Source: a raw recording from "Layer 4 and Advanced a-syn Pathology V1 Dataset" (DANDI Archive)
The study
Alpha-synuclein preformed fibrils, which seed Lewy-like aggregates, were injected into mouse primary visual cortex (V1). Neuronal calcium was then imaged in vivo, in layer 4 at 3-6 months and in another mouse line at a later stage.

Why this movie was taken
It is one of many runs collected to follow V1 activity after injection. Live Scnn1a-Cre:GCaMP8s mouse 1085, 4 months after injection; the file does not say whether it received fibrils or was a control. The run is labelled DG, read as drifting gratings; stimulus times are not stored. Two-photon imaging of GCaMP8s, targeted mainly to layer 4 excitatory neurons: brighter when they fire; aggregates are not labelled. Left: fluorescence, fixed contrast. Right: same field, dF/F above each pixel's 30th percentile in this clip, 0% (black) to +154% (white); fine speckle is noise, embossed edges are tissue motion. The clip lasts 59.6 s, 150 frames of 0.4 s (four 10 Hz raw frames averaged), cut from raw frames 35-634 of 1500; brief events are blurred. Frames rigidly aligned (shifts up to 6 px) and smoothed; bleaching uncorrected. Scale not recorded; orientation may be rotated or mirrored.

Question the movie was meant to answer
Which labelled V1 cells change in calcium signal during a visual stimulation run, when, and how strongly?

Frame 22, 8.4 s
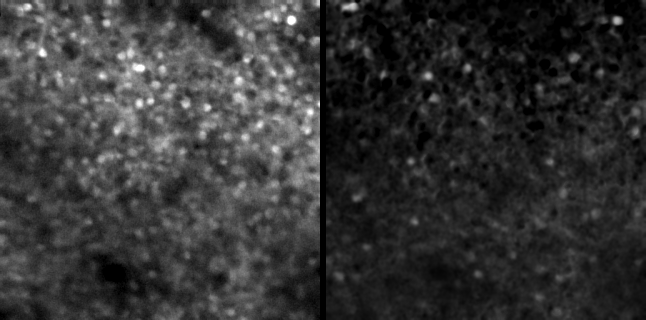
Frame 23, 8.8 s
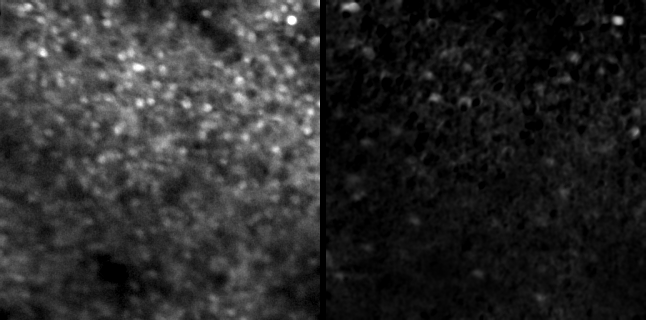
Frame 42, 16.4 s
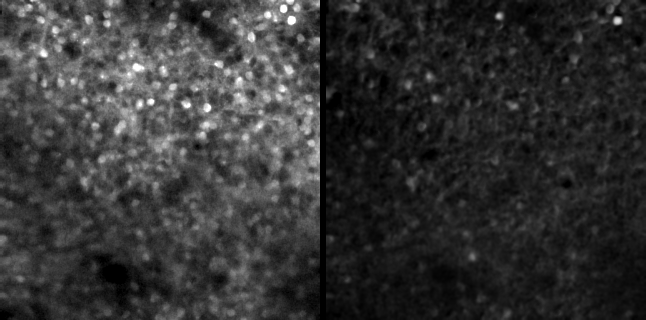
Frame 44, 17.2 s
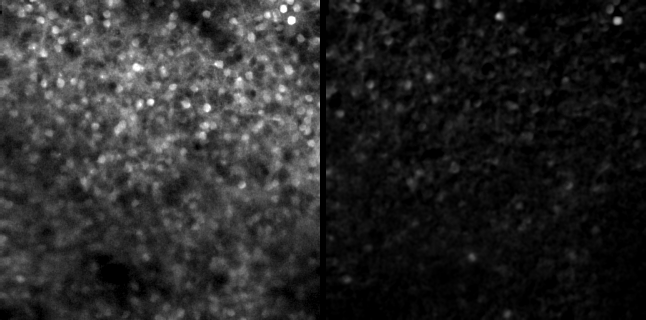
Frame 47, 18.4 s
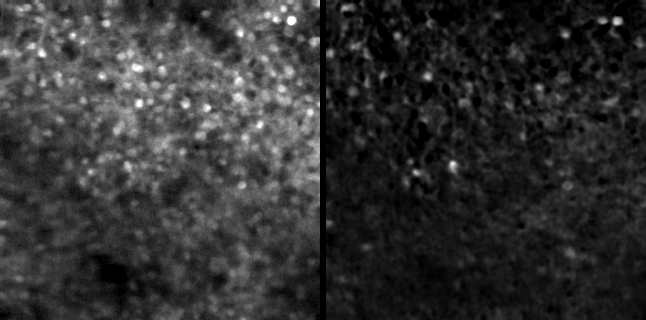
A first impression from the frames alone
Possible repeating cycle: shared swell, then tissue movement, then a quiet low-haze trough. Seen: displacement is prominent near 8.4, 18.4, 27.2, 36.4, 47.6 and 56.4 s, roughly every 9-11 s, with extra episodes near 1.6 and 39.2 s and prolonged blur around 25-31 s. Several episodes follow a haze lift noted in sharp focus: 4-8 s before 8.4 s, 23.2 s before the 25-27 s blur, 38.4 s before 39.2 s, 46.4 s before 47.6 s and 54 s before 56.4 s. Low-haze views then follow many of them (3.2, 10.0, 20.4-22.0, 32-34, 49.2 and 58.4 s). Troughs at 42.4 and 45.6 s have no movement just before them, so the link is not strict. Known: arousal and running change V1 activity. Inference: arousal could lift layer 4 drive before the mouse moves, with a withdrawal of input afterwards. A repeating stimulus that provokes both activity and movement, or slow mechanical relaxation of the plane, could give the same order. The notes treat movement mainly as contamination, and its timing relative to activity has not been tested.

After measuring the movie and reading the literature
Visual cortex brightens as the tissue starts moving
In this clip the visual cortex glow was raised by about a tenth, on average, at the start of all 10 tissue movements, but the proposed order of swell, movement and quiet dip held in only 3 of 9 testable movements, it was not a regular cycle, and what caused the glow to rise was not tested.

Does layer 4 of this mouse's visual cortex cycle through an activity swell, tissue movement and a quiet trough? Only the middle of that sequence is secure: the full order holds in 3 of 9 testable movements here, and the tests of cause could not be run, because running, pupil, stimulus times and a calcium-independent channel are missing.

Movement is real. A blur measure finds ten epochs, including all six named by the first reader, and frames visibly smear and re-sharpen. The near-regular six are a selection: all ten onsets have interval CV 0.48, and neither onsets (p=0.165) nor haze (p=0.12) show a significant 9-11 s period.

The swell coincides with movement. Fluorescence is above trend at onset in 10 of 10 movements, about 10% up in the first two bins. A lead is not shown here: the preceding 1.2 s exceeds the earlier level in 5 of 9, and its mean rise is not significant. The later dip occurs in 8 of 10 but is modest, -3.4%, p=0.044.

Other movies are mixed. With a 4 s rhythm removed, two further runs, one from another mouse, show an onset rise. Yet in the sister run raw brightness falls from before to onset in 7 of 8 movements. Compared with still moments at the same haze level, the later trough is deeper here (-5.4%) but not in the sister run (+1.2%). Swells that fall back also occur without detected displacement in all five other movies. A movement-specific trough is not established.

Four of five grating-labelled runs have a 3.95-4.0 s haze peak above autoregressive noise, though its phase is demonstrably consistent in only two of five. I infer a stimulus schedule, but one spontaneous clip with a 4.2 s peak cannot exclude a spontaneous rhythm. It explains 1.5 of 9.4 points at movement onset here.

Simulated lateral blur and re-encoding leave the mean unchanged and a 5 px shift alters it by at most 1.2%, so processing did not make the rise. Light leak is unlikely. A lasting plane shift does not explain the 20-22 s trough, but slightly altered texture after movements leaves axial motion possible. Haemodynamic change at running onset, about 1% with GFP in layer 2/3, is smaller than seen here. Averaging to 0.4 s hides finer order.

Movement-related change in layer 4 is already in print (PMC5030095). Whether activity leads movement remains open. Fibril status is unknown, so nothing bears on pathology.

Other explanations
1. Stimulus drives both haze and movement (about 12% as full account). For: 4 s rhythm; other6 onsets cluster at one 4 s phase (R=0.70, p about 0.02). Against: main R=0.43, p=0.16; pooled R=0.32, p=0.12; onset rise survives removal of the rhythm in 3 of 3 runs.

2. Axial plane displacement changes brightness (about 13% as main cause; part likely). For: rise greatest in blurred frames; texture slightly less alike after movement. Against: 7 of 10 events are already above trend in the 1.2 s before onset; texture restored at the deep 20-22 s trough; similar swells in frames without detected displacement. Transient axial motion during blur is untested.

3. Haemodynamic occlusion (about 8% as main cause; may add to the trough). For: PMC12119086 reports GFP changes with locomotion and gratings. Against: its L2/3 locomotion figure is about 1%, here about 10%. Untested here.

4. Arousal lift seconds before movement with active withdrawal afterwards (about 7%). For: +12 to +13% in the frame before 39.2 and 47.6 s; pooled residual before (p=0.011) and after (p=0.001). Against: full order 3 of 9; before-onset not significant in this clip; trough not deeper than matched still decay in other6.

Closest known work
Nearest: PMC5030095 (passages opened): two-photon imaging of V1 layers 2/3 and 4 in awake mice; locomotion responses of layer 4 cells do not differ significantly from layer 2/3. Same: movement-related change in layer 4 V1. Differs: locomotion measured, single cells with neuropil removed. Left as new: at most a pre-movement lift plus a movement-specific trough in whole-field layer 4 fluorescence, neither established here.

PMC12119086 (passages opened): GFP in V1 rises about 1% at locomotion onset and falls to gratings; discusses brain movement. Same: movement-locked brightness change. Differs: activity-independent marker, much smaller, layers 2/3 and 5.

PMC9905016 (passages opened): small sound-evoked body movements predict V1 activity and precede it by about 28 ms. Same: V1 activity time-locked to movement. Differs: sound, electrophysiology; a time scale this clip cannot resolve.

PMC5519560 (passages opened): grating-driven and spatially coherent neuropil fluctuations in layer 2/3 V1. Same: shared haze. Differs: layer, no movement trigger.

PMC10089924 (passages opened): neuronal and astrocyte calcium fluctuate with movement and pupil; arousal-associated neuronal activity falls after astrocyte events. Differs: astrocyte-triggered.

PMC8643497 (passages opened): alpha-synuclein seeding, whisking and stationary epochs analysed separately. Differs: striatal seeding, GCaMP6s with mRuby2.

PMC5883328 (abstract only): arousal effects on V1 by voltage imaging.

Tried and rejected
Ordinary sharpness (high-pass SD over mean) rejected as a motion measure: diluted by haze (r=-0.63 with the mean). Coarse patch shifts too insensitive (whole pixel). Light leak rejected. Lateral blur, shift and 8-bit encoding rejected as cause of a 10% rise by simulation. 9-11 s cycle rejected. Strict phase-preserving shifts underpowered (14 shifts). An early-onset test with 0.5 px edge offsets merged epochs through slow drift, leaving 3 isolated main events; weak, replaced for the main clip by a check. My first statement that the 4 s phase is stable in all five DG clips was withdrawn after an AR(3) test: 2 of 5 at p<0.05. Tests are many and p values uncorrected; the circular-shift floor is 0.007. Not runnable: calcium-independent channel, all 1500 raw frames, running, pupil, stimulus times.

